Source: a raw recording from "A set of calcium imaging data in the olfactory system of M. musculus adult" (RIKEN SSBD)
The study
In vivo two-photon GCaMP imaging (Olympus FV1000) of sensory neuron cell bodies, their axon terminals in olfactory bulb glomeruli, and mitral/tufted (M/T) cell dendrites and cell bodies in adult mice. The experiments compare activity during nasal airflow (natural breathing, artificial sniffing or continuous flow) and during odors at several dilutions.

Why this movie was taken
It is one of a series of short scans of the dorsal bulb recording ongoing activity, with no odor listed, in M/T cell dendrites in glomeruli of an anesthetized mouse. The indicator is GCaMP3 (brighter when calcium rises). Both panels show the same 509 x 509 µm field, 1.99 µm per pixel. Left: fluorescence (gray, lightly smoothed). Right: dF/F against the whole-movie mean, 5 µm blur (black no change, red to yellow to white increase, blue to cyan decrease). There are only 3 frames, 0.429 s apart (0.0 to 0.9 s), so the baseline is the mean of these same frames. Sniff times are unknown and the scan is too slow to resolve sniffs; flicker or banding may be aliasing. Motion and bleaching are uncorrected, and detector offset is not subtracted.

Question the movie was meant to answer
Without a listed odor, does fluorescence in M/T dendrites change between frames, and if so, where in the field?

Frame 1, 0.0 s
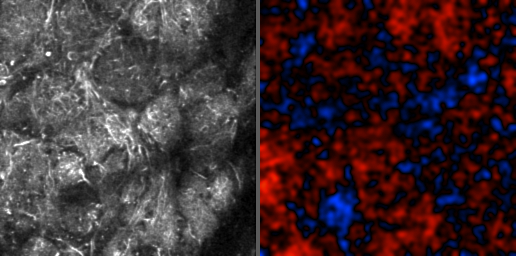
The mouse olfactory bulb gathers smell input in glomeruli, roughly spherical knots of neuropil where the axons of sensory neurons expressing the same odorant receptor meet the apical dendritic tufts of mitral and tufted (M/T) cells. Sensory glutamate depolarizes these tufts, calcium enters, and GCaMP3 brightens, while periglomerular and other local interneurons restrain the response. From other work, airflow alone can drive some sensory neurons, which are mechanosensitive as well as odor-sensitive, so M/T cells may follow breathing without added odor (PMC5179112). This scan asks whether their tufts fluctuate with no odor listed.

Here the M/T tufts fill many glomeruli with fine, tangled branches, and thicker dendrites run in bundles between them. One large glomerulus is dim with only sparse bright processes; indicator expression, focal depth or resting calcium could explain that, so brightness alone does not rank activity.

Most M/T tissue starts slightly above its three-frame mean, so the field as a whole must be dimmer later. The start is highest, by about 5-6%, in tufts along one edge of the field and in the bright glomeruli on the far side of the large dim one. The clearest exception is a compact, glomerulus-sized patch about 5% below its mean, lying mostly on tuft neuropil and reaching into the dim region beside it. It could be a tuft before a calcium rise, but movement remains possible. A weaker, patchy low runs through the bright rounded glomerulus beside the central dendrite bundle and may reflect breathing sampled line by line.

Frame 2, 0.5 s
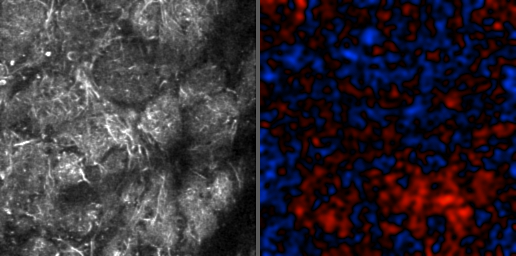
M/T tufts in different glomeruli shift in opposite directions over this interval, so any drive without added odor is not uniform across the bulb. The compact patch climbs by about 8%, from below its mean to mostly slightly above it. The rise is larger in the tuft neuropil than in the dim region it overlaps. This fits calcium entering that tuft, as the earlier note suggested, but one step cannot exclude movement in depth.

The strongest signal is now in two neighbouring glomerular territories to one side of that patch, but they reach it differently. The outer territory rises by about 5%, together with part of the dim gap between them. The inner one was already raised and changes little overall, gaining mainly along its dendrite bundle. Breath-driven input arriving at different times could do this, as could out-of-focus neuropil fluorescence or a small shift in depth. Meanwhile the tufts along the opposite edge fall by about 8% to below their mean, and the bright glomeruli beyond the large dim one drop by about 6%.

Some of these opposing changes occur at the same scan lines, so one breath phase shared by all glomeruli cannot explain them. Breathing is still possible if glomeruli follow it with different timing, as M/T cells do in other work with odor inhalation (PMC6597857). The dendrites keep their layout, which argues against large sideways movement.

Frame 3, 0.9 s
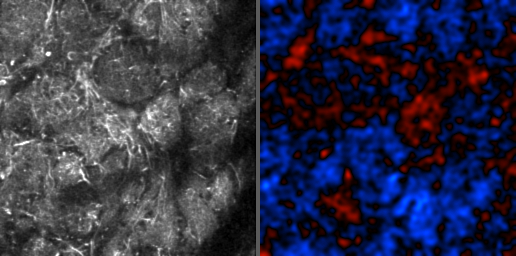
M/T fluorescence falls across most of the field, about 5% below its starting average and with about 70% of the tissue now under its mean, while a few glomeruli move the other way. The raised signal in the two neighbouring glomerular territories does not last: within 0.43 s their tufts drop by about 11%, and the dendrite bundle crossing the inner one by about 15%. Calcium clearance after a brief input could contribute. However, the inner territory was already slightly raised at the start and the outer one near its mean, and both end below those levels. An earlier breath-driven signal still decaying, local inhibition or a focal shift might explain that. Tufts along the opposite edge keep dimming; bleaching could add to the general loss but cannot produce local rises.

A bright, rounded glomerulus beside the central dendrite bundle now rises by about 6% across much of its tuft, while the tissue around it falls slightly. Its outline resembles the glomerulus's own borders, making it the best candidate here for glomerulus-specific M/T activity. The compact patch stays slightly above its mean, although less than before in its neuropil.

Elsewhere, broad bands cross glomerular borders, so depth movement and line-by-line breathing remain plausible; sideways movement is negligible. M/T fluorescence varies locally without a listed odor, but three frames cannot establish rhythm or cause.

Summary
In olfactory bulb glomeruli, sensory axons excite M/T dendritic tufts. Calcium entry brightens GCaMP3, while local interneurons restrain the response. In other work, airflow alone can drive some of these inputs (PMC5179112).

Here tufts pack many glomeruli, dendrite bundles run between them, and the layout holds throughout. A mature mitral cell's primary dendrite serves one glomerulus (PMC6325062), so these bundles need not link glomeruli. At 0.0 s most tissue lies slightly above its three-frame mean, most clearly along one edge and in the bright glomeruli beyond the large dim one; a compact patch of tuft neuropil beside a dim region is low. By 0.5 s the patch rises about 8% and an outer glomerular territory about 5%; its inner neighbour, already raised, gains mainly along its dendrite bundle, while the edge tufts and bright glomeruli drop. By 0.9 s the whole field averages about 5% below its start and both territories fall about 11%, but one bright, rounded glomerulus rises about 6% and the patch stays slightly raised. Airflow-driven calcium entry with clearance or inhibition could contribute; depth shifts, and bleaching for the overall loss, also fit.

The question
Partly answered. Fluorescence does change between frames without a listed odor, in different places at different times: the compact patch (low at 0.0 s, raised at 0.5 and 0.9 s), the two neighbouring territories (raised at 0.5 s, low at 0.9 s), the edge tufts and bright glomeruli (falling throughout), and the bright rounded glomerulus (raised at 0.9 s). These areas are large enough that pixel noise alone is unlikely, and sideways movement is negligible. The rounded glomerulus matches a glomerular outline best, so it is the best candidate for M/T activity. In a faster scan of this series, also with no odor listed, one whole glomerulus brightened by about 20% within its own borders, so such activity is plausible here. Two of three faster scans also show a shared rhythm near 2.7 Hz, whose 0.37 s cycle this movie cannot follow. Because the baseline is the mean of these three frames, a rise in one forces lower values in others, so a fall below the mean is not evidence of inhibition. The movie cannot establish calcium as the cause, or any link to breathing.

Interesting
1. The bright glomerulus rises across much of its tuft at 0.9 s while most tissue falls. Its M/T cells may share input or be coupled within the glomerulus. Confidence low to moderate. Test: longer, faster scans with sniff recording, before and after blocking glutamate receptors.

2. The patch changes mostly in tuft neuropil and less in the dim region it overlaps. This favours the tuft, but the dim area might be a vessel or its shadow, so blood-volume change or pulsation could mimic calcium. Confidence low. Test: label plasma and image a calcium-insensitive fluorophore in the same cells.

3. The large glomerulus is dim with sparse bright processes and shows no glomerulus-wide rise. It may have few labelled M/T cells, or quiet tufts with low resting calcium. Confidence high for the appearance, low for the cause. Test: take a depth stack, stain for GCaMP, and apply an odor that activates this glomerulus.

